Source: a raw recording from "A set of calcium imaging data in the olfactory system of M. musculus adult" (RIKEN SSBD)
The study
In vivo two-photon GCaMP imaging at several stages of the adult mouse olfactory system, comparing activity during nasal airflow and during odors at several dilutions.

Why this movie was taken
It is one trial of a concentration series that includes valeraldehyde at several dilutions, benzaldehyde and no-odor blanks. The mouse is alive and tracheotomized, with artificial sniffing, one cycle per 0.6 s (inferred). GCaMP3 (brighter when calcium rises) reports mitral/tufted cells of the olfactory bulb, probably their dendrites in glomeruli (inferred). The odor, valeraldehyde 1:2700, is inferred from the file label. Stimulus times are not recorded; odor onset is put at about 55 s, inferred from sampled trials of the series; its end is unknown. Both panels show the same 501 x 24 µm strip (0.66 µm per pixel, enlarged 3x). Top: fluorescence in gray, lightly smoothed. Bottom: dF/F against the mean of 48-53 s, blurred by 4 µm: black no change, red +30%, yellow +80%, white +150% or more, blue -25%, cyan -50%. There are 198 frames, 0.111 s apart, each the mean of 3 scans, covering 48.0-69.8 s of a 73 s recording. Motion and bleaching are not corrected, and the detector offset is not subtracted. The recording was not chosen for what it shows and may be uneventful.

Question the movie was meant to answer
Does mitral/tufted cell calcium change during this odor trial and, if so, where along the strip, when and in which direction?

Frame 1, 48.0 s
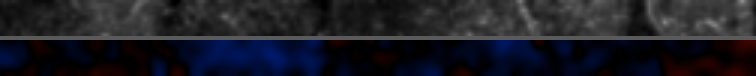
The mitral and tufted cells here are at their pre-odor baseline, about 7 s before the expected odor onset. They are the output neurons of the olfactory bulb. Each normally sends an apical dendrite into one glomerulus, where axons of sensory neurons sharing one odorant receptor release glutamate, while periglomerular, short-axon and granule cells inhibit or temporally shape their firing. Depolarization and spiking let calcium in, which brightens GCaMP3.

The strip probably crosses several glomeruli: mottled neuropil, likely tangled dendritic tufts, forms patches separated by darker gaps about 110, 215 and 425 µm from its left end, and a brighter thin process, perhaps a dendrite, lies near 350 µm. The darker gaps could be glomerular borders or blood vessels.

Calcium is low but not uniform. The patch between about 125 and 215 µm sits modestly below its own 48–53 s mean, while the tissue beyond 440 µm is slightly above. Artificial sniffing every 0.6 s can drive bulbar activity through airflow alone, so the dip may be one sniff phase; a single frame cannot separate that from slow fluctuation, movement or noise. Valeraldehyde, an aliphatic aldehyde, should test which glomeruli are excited or suppressed beyond this airflow-driven background.

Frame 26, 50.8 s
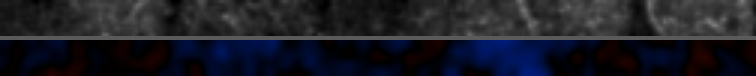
The mitral and tufted cells are still in their pre-odor background, and their calcium drifts modestly above and below baseline. The patch at 125–215 µm, low at 48.0 s, is slightly high by 48.9–49.3 s and low again by 50.3 s, so its first dip was not lasting suppression.

Neighboring patches do not move entirely together. At 49.3 s the neuropil at about 370–415 µm is highest; at 49.9 s the modest rise lies mainly at 205–360 µm. By 50.3 s most of the strip is below baseline, most clearly at 300–360 µm, while 370–415 µm stays near baseline. This sharp change near 360 µm, beside the bright process, may mark a border between glomeruli with different receptor input.

Between 215 and 360 µm calcium rises and falls once per 0.6 s sniff, cresting near 48.2, 48.8, 49.4, 50.0 and 50.6 s and swinging about 5–10% either way at 300–360 µm. Airflow-driven sensory input, shaped by periglomerular inhibition, is the likely source. The patches at 125–215 and 370–415 µm drift more slowly and hardly follow it, which noise or a shift of the whole tissue would not predict.

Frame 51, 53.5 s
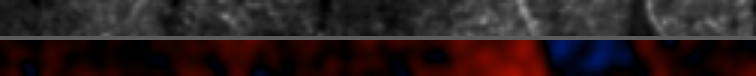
The mitral and tufted cells are still probably before odor, and neighboring glomeruli show different kinds of background activity. At 300–360 µm calcium keeps the sniff rhythm, cresting near 51.8, 52.4, 53.0 and 53.5 s with dips between, including 52.6 s; the last crest is about 12% above baseline, 20% at most locally, no larger than those at 48.2 and 52.4 s.

The patch at 365–415 µm does not follow these crests. It makes one isolated rise of about 15% at 51.9 s, over within 0.3 s, and is about 5% below baseline by 53.5 s, which is why the contrast across 360 µm keeps appearing and reversing. Glomeruli differ in how strongly airflow drives them (PMC13116878), so this pair more likely differs in coupling to the sniff than in sniff phase. A shift in depth would have to spare one neighbor while moving the other, so it is less likely.

The 125–215 µm patch is mostly low from 50.8 to 51.7 s, then flares to about 10% at 52.4 s and settles slightly high. Slower, probably spontaneous activity therefore accompanies the sniff rhythm.

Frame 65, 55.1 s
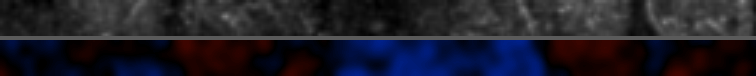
The mitral and tufted cells show no clear odor response yet; their calcium still fluctuates around baseline as the expected onset arrives. The rise at 300–360 µm is gone by 53.8 s, so it was transient. The same tissue is low at 54.5 s, slightly high at 54.8 s and low again at 55.1 s, when a dip of about 5–10% spans 220–360 µm. Its neighbor at 365–425 µm rises about 10% together with it at 54.8 s, then stays slightly high while it falls, preserving the boundary near 360 µm.

The two dips lie 0.6 s apart, as airflow-driven input would predict. The fall after 54.8 s is quick for GCaMP3, which normally loses its signal over several hundred milliseconds, but a pause in ongoing firing can contribute. The thin process near 350 µm dims with both dips, as a dendrite serving the same glomerulus should. Depth movement cannot be ruled out frame by frame, yet the dips stop at the border with the next glomerulus. A dip this brief cannot be called odor inhibition.

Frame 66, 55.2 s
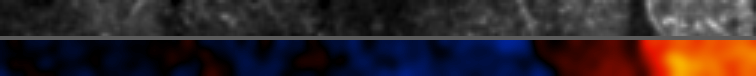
The mitral and tufted cells of one glomerulus, beyond about 425 µm, have probably begun their odor response. Their calcium signal jumps from near baseline to roughly 40–65% above it within one 0.11 s frame, well beyond the earlier fluctuations. The whole visible patch brightens together while its fine structure stays in place, so tissue movement is a poor explanation.

Valeraldehyde has probably reached sensory neurons sharing one receptor. Their axons converge here, and near-synchronous glutamate release would depolarize the whole dendritic tuft and open calcium channels. The abrupt limit at the dark gap near 425 µm supports a glomerular border there.

The neighbor at 360–425 µm rises only modestly, within its earlier range; weak drive or out-of-focus light from the active patch could explain it. Most tissue farther away remains slightly low, but it was low already, so lateral inhibition is not shown. Onset is only inferred, but the same glomerulus is flat at this moment in the blank trial of the series and jumps at this moment in a weaker valeraldehyde trial, so a spontaneous burst is unlikely.

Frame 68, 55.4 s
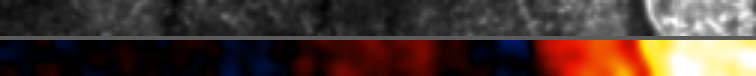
The mitral and tufted cells of a second glomerulus, at about 355–420 µm, now join the response. Their calcium climbs from roughly 10% to 30–50% above baseline in 0.2 s, exceeding their earlier fluctuations. I gave too much weight to out-of-focus light: the rise peaks near 400 µm, is weaker in the dark gap and stops sharply near 355 µm, as local dendritic calcium would, although some spillover may remain.

Beyond 425 µm, the first glomerulus climbs past 100%, reaching about 150% in places. Its continuing rise fits a burst of spikes during one sniff, with calcium and GCaMP3 signal accumulating faster than they clear. The neighbor's smaller, later-looking rise could reflect a receptor less sensitive to valeraldehyde, or simply weaker drive that emerges from noise later.

The tissue at 315–350 µm stays near or slightly below baseline, so the drive is selective. The modest rise at 195–290 µm remains within background, and neither inhibition nor repetition with the next sniff is shown yet.

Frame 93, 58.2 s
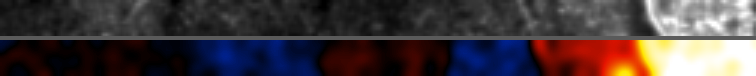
The mitral and tufted cells of the first glomerulus, beyond 425 µm, sustain their response for about 3 s, making a single spontaneous burst unlikely. Repeated sniffs renew the drive before GCaMP3 decays: calcium crests once per 0.6 s cycle, at an estimated 170% above baseline near 55.9 and 56.5 s, with troughs of about 130% at 56.2 and 56.9 s and nearer 120% at 57.4 and 58.0 s. The slow slide of crests and troughs suggests mild adaptation.

Between 355 and 425 µm, the response peaks near 55.9 s and then weakens, especially away from the active neighbor. Receptor adaptation, presynaptic inhibition or periglomerular inhibition could explain this. A persistent hot spot near 412 µm may be a process of either glomerulus.

A third glomerulus at 215–300 µm joins weakly, with sniff-paced crests of about 15–20% at 56.0, 56.6 and 57.2 s, probably a modest odor drive. Its neighbor at 300–355 µm falls about 15% below baseline at 56.3–56.9 s, and its sniff crests now barely reach baseline, as selective lateral inhibition could produce. The blank trial shows no such lowering there, but the 1:8100 trial shows little, so suppression stays provisional. The low at 125–210 µm from 56.9 s has a counterpart in the blank and is probably background.

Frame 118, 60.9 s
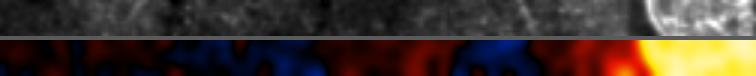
The mitral and tufted cells beyond 425 µm stay strongly excited, and their calcium rises and falls visibly. It drops to roughly 100–110% above baseline at 58.6 and 60.4–60.9 s and reaches about 140–155% at 58.2, 59.5 and 60.1 s. These times, with the dips at 56.3 and 56.9 s, fit a 0.6 s cycle, so each sniff probably renews receptor drive and GCaMP3 decays only partly between pulses.

The glomerulus at 355–425 µm keeps weakening, consistent with adaptation or inhibition. Its spot near 412 µm roughly follows the stronger neighbor, hinting at a process or scattered light from there.

The tissue at 215–300 µm pulses with the sniff, cresting at about 20% at 59.1 s and 10–15% at 59.6, 60.2 and 60.7 s. Its average stays several percent above its pre-odor level, which is little changed in the blank trial, so a weak odor drive on top of its airflow rhythm is more likely than chance activity.

The patch at 125–210 µm returns to baseline by 60.1 s. At 300–355 µm sniff crests touch or slightly pass baseline at 59.5 s and troughs reach about 10% below it, so any suppression is modest and interrupted by every sniff.

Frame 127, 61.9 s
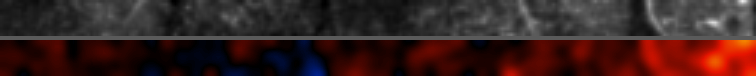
The mitral and tufted cells beyond 425 µm are losing their odor drive. Their calcium crests once more near 125% above baseline at 61.3 s, then falls steadily to about 25% by 61.9 s, when the 0.6 s rhythm predicted another peak. That missing renewal suggests valeraldehyde delivery ended after about 6 s of response; responses to weaker valeraldehyde and to benzaldehyde in the same series also collapse at this time. The decline, with a time constant near 0.4 s, fits calcium clearance and GCaMP3 decay, while a local spot near 474 µm stays higher, at almost 50%.

The glomerulus at 355–425 µm briefly does the opposite: away from the active neighbor its calcium climbs from under 10% at 61.1 s to just over 20% at 61.4–61.7 s, then falls back below 10% by 61.9 s. Scattered light cannot explain a rise while the brighter neighbor dims; release from inhibition could, but this glomerulus makes swings of up to 30% in the blank trial, so spontaneous activity is as likely. Its spot near 412 µm fades with the neighbor, strengthening the link proposed earlier.

The tissue at 300–355 µm dips at 61.1 and 61.6–61.7 s and is slightly high by 61.9 s, so its lows look sniff-paced rather than like steady suppression.

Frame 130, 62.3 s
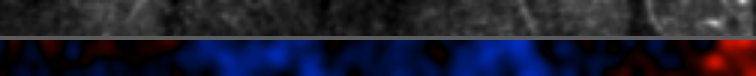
The mitral and tufted cells beyond 425 µm keep losing calcium without renewed drive, supporting the end of the main valeraldehyde input, but they recover unevenly. The side nearest the gap falls from about 20% above baseline to baseline by 62.3 s, while the part beyond about 465 µm remains 10–15% above and the spot near 474 µm about 25%. Those processes may have accumulated more calcium or still be firing, and they could belong to a different glomerulus. The neighbor at 355–425 µm also returns to about baseline.

At 62.1 s the tissue on either side of about 215 µm has opposite signs, suggesting another functional border. By 62.3 s both sides are low, and 300–360 µm reaches about 11% below baseline. That dip follows those at 61.1 and 61.6–61.7 s by roughly one sniff each, so airflow pacing fits better than lasting post-odor inhibition. The tissue left of the gap near 110 µm takes no part, and the dip is deepest where the sniff rhythm was strongest before odor, so a general depth shift is unlikely to explain the responding cells' recovery.

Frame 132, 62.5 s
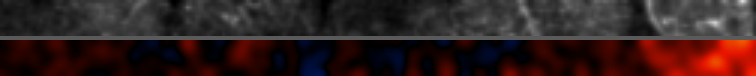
The mitral and tufted cells beyond 425 µm regain calcium, so their drive has not ended cleanly. The side nearest the gap, at baseline at 62.3 s, starts to rise by 62.4 s and reaches roughly 17% above baseline by 62.5 s; the part beyond 465 µm climbs to about 30%. This falls about two sniffs after the 61.3 s peak, so the next sniff may have carried residual valeraldehyde, or airflow may be driving still-excitable cells. The missing peak at 61.9 s still fits the end of the main delivery, since this pulse is a small fraction of those before it. Both sides now rise together up to the gap, which weakens the idea that they are separate glomeruli.

The sniff-paced glomeruli also recover, 300–360 µm from about 11% below baseline to near it, and the process near 350 µm brightens with them, as a dendrite of that glomerulus should. This argues against lasting suppression. The larger rise beyond the gap is about three times the sniff swing seen there before odor, so it includes new calcium entry beyond ordinary airflow rhythm.

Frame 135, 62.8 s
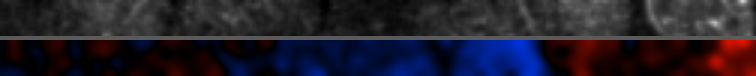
The mitral and tufted cells beyond 425 µm answer the latest sniff with only a brief calcium pulse, so whatever still drives them is much weaker than during the response. They hold at about 23% above baseline at 62.5-62.6 s, far below the crests above 100% during the response. By 62.8 s the side nearest the gap is only about 4% above baseline, while the part beyond 470 µm keeps roughly 10–15%. This unevenness repeats that of 62.3 s, so a functional difference within the patch remains possible; calcium load or clearance may differ, or these may be separate tufts.

The tissue at 300-360 µm falls progressively from 62.6 s to about 15% below baseline, roughly one sniff after its 62.3 s dip, and 210-300 µm follows more weakly. The neighbor at 365-425 µm stays slightly high across the sharp border, so uniform depth movement is a poor explanation. A sniff-timed pause in airflow drive, with or without inhibition, is the likely cause, and the dimming process near 350 µm would then share it.

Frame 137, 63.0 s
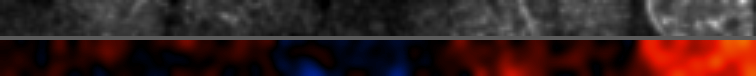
The mitral and tufted cells beyond 425 µm respond again with the next sniff, their calcium rising from about 12% to 30% above baseline between 62.9 and 63.0 s, right up to the gap. The previous rise began near 62.4 s, so this renewal comes about 0.6 s later and is already larger. The drive is therefore not simply fading: it now looks like a smaller pulse repeated each sniff. Before odor these cells swung only about 3% either way with each sniff, so residual valeraldehyde is more likely than airflow alone, although heightened excitability after the response could let airflow drive them.

The tissue at 300-360 µm swings in the same step from about 10% below baseline to 10% above, so its dip was again not lasting suppression. Shared sniff input explains this, and the process near 350 µm brightens with it. But 365-425 µm barely changes and parts of 185-265 µm stay slightly low, which argues against a uniform shift.

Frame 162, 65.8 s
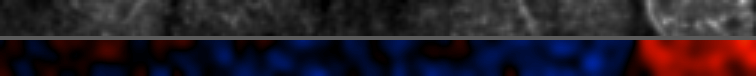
The mitral and tufted cells beyond 425 µm keep pulsing with every sniff instead of winding down. Their calcium crests near 63.2, 63.7, 64.4, 64.9 and 65.5 s at a steady 40–45% above baseline and falls to 13–20% between, ending at about 19% at 65.8 s in the next trough. The pulses have grown since 62.5 s and then held, so the glomerulus is being driven afresh each cycle. Lingering valeraldehyde at a lower concentration, with drive reduced by receptor adaptation or presynaptic inhibition, could do this, as could airflow acting on more excitable cells. Airflow on its own is a weak candidate: in the blank trial the same glomerulus swings by only about 1% at this time.

The tissue at 300-355 µm moves in step, high at 64.4 and 64.9 s and low at 63.5 and 65.4-65.8 s, which points to shared sniff timing. The once-excited glomerulus at 365-425 µm has no such rhythm and tends slightly below baseline, even at 64.4 s while both neighbors are high, reaching about -7% by 65.8 s. Local inhibition could produce this undershoot, but it is hardly deeper than the drift seen before odor.

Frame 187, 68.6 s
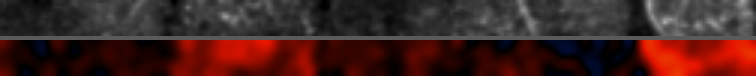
The mitral and tufted cells beyond 425 µm still pulse with each sniff, but the pulses now shrink. Crests fall from about 42% above baseline at 66.2 s to 37% at 66.7, 31% at 67.4, 29% at 67.9 and 26% at 68.6 s, and troughs from about 13% to 6–9% by 67.7–68.3 s. A gradual decline like this fits lingering odor washing out or excitability waning; the movie cannot separate them.

A different group now becomes active. Cells at about 115-210 µm go from slightly low at 66.3 s to about 14% above baseline at 68.0 s, drop back, and reach 17–19% at 68.5–68.6 s, two pulses about one sniff apart. They fill the patch between two dark gaps, supporting a separate glomerulus. Coming some 13 s after the presumed onset, and matched by a similar flare in the blank trial, they are probably spontaneous or airflow-driven.

The low I raised as undershoot at 365-425 µm reverses by 66.3 s, so lasting inhibition is unlikely. At 67.7 s these cells are slightly high while 300-355 µm falls about 10%, again separating the neighbors.

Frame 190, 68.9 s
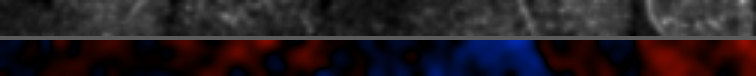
The mitral and tufted cells in several glomeruli enter a low phase together, so their latest calcium rise was another brief pulse. Beyond 425 µm, calcium falls over 0.3 s from about 26% to 8% above baseline. The part beyond 465 µm is now no higher than the side nearest the gap, which weakens my suggestion that these are separate tufts.

The group at 115-210 µm also drops, from about 17% to 4%, so I made too much of its becoming active. Cells at 215-290 µm peak about 0.1 s later, then fall, while those at 300-355 µm go from about 5% above baseline to 8% below it. All this falls within one sniff cycle, so a shared gap between airflow-driven inputs is the simplest cause, with small differences in timing between glomeruli.

The fall beyond 425 µm fits the clearance seen when the main response ended, so movement is not needed to explain it. At 365-425 µm calcium edges up to baseline across the sharp border, which also argues against movement.

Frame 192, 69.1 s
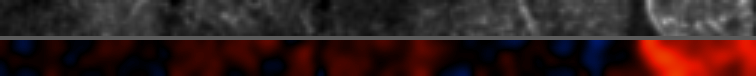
The mitral and tufted cells beyond 425 µm respond again, probably to the next sniff, so the low at 68.9 s was a trough between pulses. Their calcium climbs from about 8% above baseline to 19% at 69.0 s and 25% at 69.1 s, about 0.5–0.6 s after the high at 68.6 s and close to the 0.6 s cycle. Fine structure stays in place and the glomerulus at 365-425 µm remains near baseline or slightly low, so local calcium entry explains this better than movement. The rise is now strongest beside the gap, reversing the unevenness of 62.3-62.8 s; both sides probably share input, with the balance varying between sniffs.

The cells at 300-355 µm return from about 8% below baseline to near it by 69.0 s, again arguing against lasting inhibition. Those at 215-290 µm turn slightly high one frame later, but within background. Some 14 s after presumed onset, continuing odor and airflow-driven excitability remain indistinguishable.

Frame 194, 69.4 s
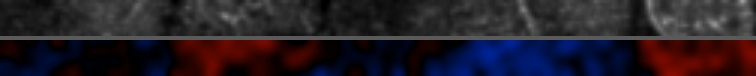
The mitral and tufted cells beyond 425 µm let their latest pulse subside, falling from about 25% above baseline at 69.1 s to 18% at 69.2 s and 10% by 69.4 s. This low comes about 0.5 s after the one at 68.9 s, so it fits calcium clearance between sniffs and does not show the response ending.

The cells at 300-395 µm dip together, deepest near 310-350 µm at about 10% below baseline. The functional border near 360 µm that I leaned on earlier barely shows here, so those neighbors can share a low, perhaps by coincidence of a sniff trough with slow drift on the other side, or through common inhibition.

Cells at 115-185 µm meanwhile stay about 5-10% above baseline, opposite to the rest, which argues against uniform depth movement or bleaching alone. Their rise is no larger than their background swings, so airflow or spontaneous firing is enough to explain it.

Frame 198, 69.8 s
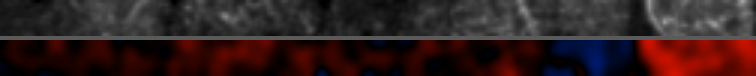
The mitral and tufted cells beyond 425 µm begin another pulse. Their calcium reaches its low at 69.5 s, about 5% above baseline, then climbs to roughly 20% by 69.7-69.8 s. I placed this trough slightly early at 69.4 s; it actually follows the 68.9 s trough by about 0.6 s, matching one sniff. Sniff-locked input therefore still drives this glomerulus some 14 s after the presumed onset, but the crest is now about half the 40–45% reached at 63.7–66.2 s, so the drive is waning. Lingering odor and airflow on excitable cells remain indistinguishable.

The cells at 300-355 µm bottom out at 69.5 s, near 14% below baseline, and those at 215-290 µm dip with them; both are slightly high by 69.8 s. Shared sniff timing explains this, and the process near 350 µm dims and recovers with its glomerulus. The neighbor at 365-420 µm stays about 5% low at the end, so the border near 360 µm reappears, and uniform movement cannot explain it. Only the glomerulus beyond 425 µm keeps a lasting elevation; no lasting suppression is established.

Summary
Mitral and tufted cells receive glutamate in glomeruli from sensory neurons that share one receptor, while interneurons adjust their firing; spiking lets in calcium, which brightens GCaMP3. Before odor (48.0-55.1 s), calcium at 215-360 µm, and weakly beyond 425 µm, followed each 0.6 s sniff by up to about 10%, while 125-215 and 365-420 µm drifted and flared irregularly by 10-15%. At 55.2 s the cells beyond 425 µm, probably one glomerulus, jumped about 50% within one frame and passed 130% by 55.4 s. The neighbor at 355-425 µm followed more weakly, reaching 30-45% by 55.4 s, peaking near 55.9 s, then fading. The strong glomerulus crested at an estimated 170% near 56 s and then slid slowly, swinging with each sniff between about 100% and 150% until 61.3 s. It fell to about 25% by 61.9 s and near baseline by 62.3 s, with a time constant near 0.4 s. It then pulsed with every sniff: crests grew to 40-45% by 63.7 s, held until 66.2 s and shrank to about 20% by 69.7 s. Meanwhile 215-300 µm rose weakly during the odor, and 300-355 µm sat a few percent low. Movement is a poor explanation for the rhythm, because it stops sharply at glomerular borders.

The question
Yes, calcium rises during this trial, and the movie answers where, when and in which direction clearly. Beyond 425 µm it rises strongly from 55.2 s (55.4 s frame) until about 61.3 s, then persists as smaller, eventually shrinking pulses (68.6 and 69.8 s). At 355-425 µm it rises moderately from about 55.4 s and is back near baseline by 62.3 s. At 215-300 µm it averages about 9% above baseline during the odor, against 2% in the blank. The 300-355 µm tissue averages about 6% below baseline, against 1% in the blank and in the 1:8100 trial, so modest suppression is possible but not established, and nothing stays suppressed afterward. The link to valeraldehyde is well supported for the main response: in the blank trial the same glomerulus rises only about 12%, with benzaldehyde about 8%, while 1:8100 valeraldehyde evokes a response at least as large with the same onset and end. Stimulus times are still inferred.

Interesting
1. The strong glomerulus keeps pulsing after its large response collapses at 61.3-62.3 s. Odor may linger in the nose, or airflow may drive more excitable cells. I am confident of the pulses, which recur after 1:8100 and are nearly absent in the blank (about 1%), so airflow alone without prior odor is not enough. Their growth and later shrinkage are unexplained. Recorded odor concentration and sniffing paused after odor would separate the causes.

2. The neighbor's response weakens within seconds while the strong glomerulus stays high, then briefly rises near 61.5 s as the strong one dims. This could reflect adaptation plus release from lateral inhibition. My confidence in release is low, since it is one event of about 20% and this glomerulus makes swings of up to 30% in the blank. Repeated trials, imaging of sensory axons and silencing of periglomerular or short-axon cells could test it.

3. Before odor, cells at 300-360 µm follow each sniff while those at 365-420 µm do not, and only the latter are excited by the odor. They are probably two glomeruli with different sensitivity to airflow, which in other work varies between glomeruli (PMC13116878), rather than glomeruli preferring opposite sniff phases: the clearly sniff-locked groups crest within about 0.1 s of one another. After benzaldehyde in another trial, the 300-360 µm rhythm disappears while sniff pulses continue beyond 425 µm, so it reflects neural activity. Sniff-triggered averages with recorded airflow and a calcium-insensitive reference label would help.

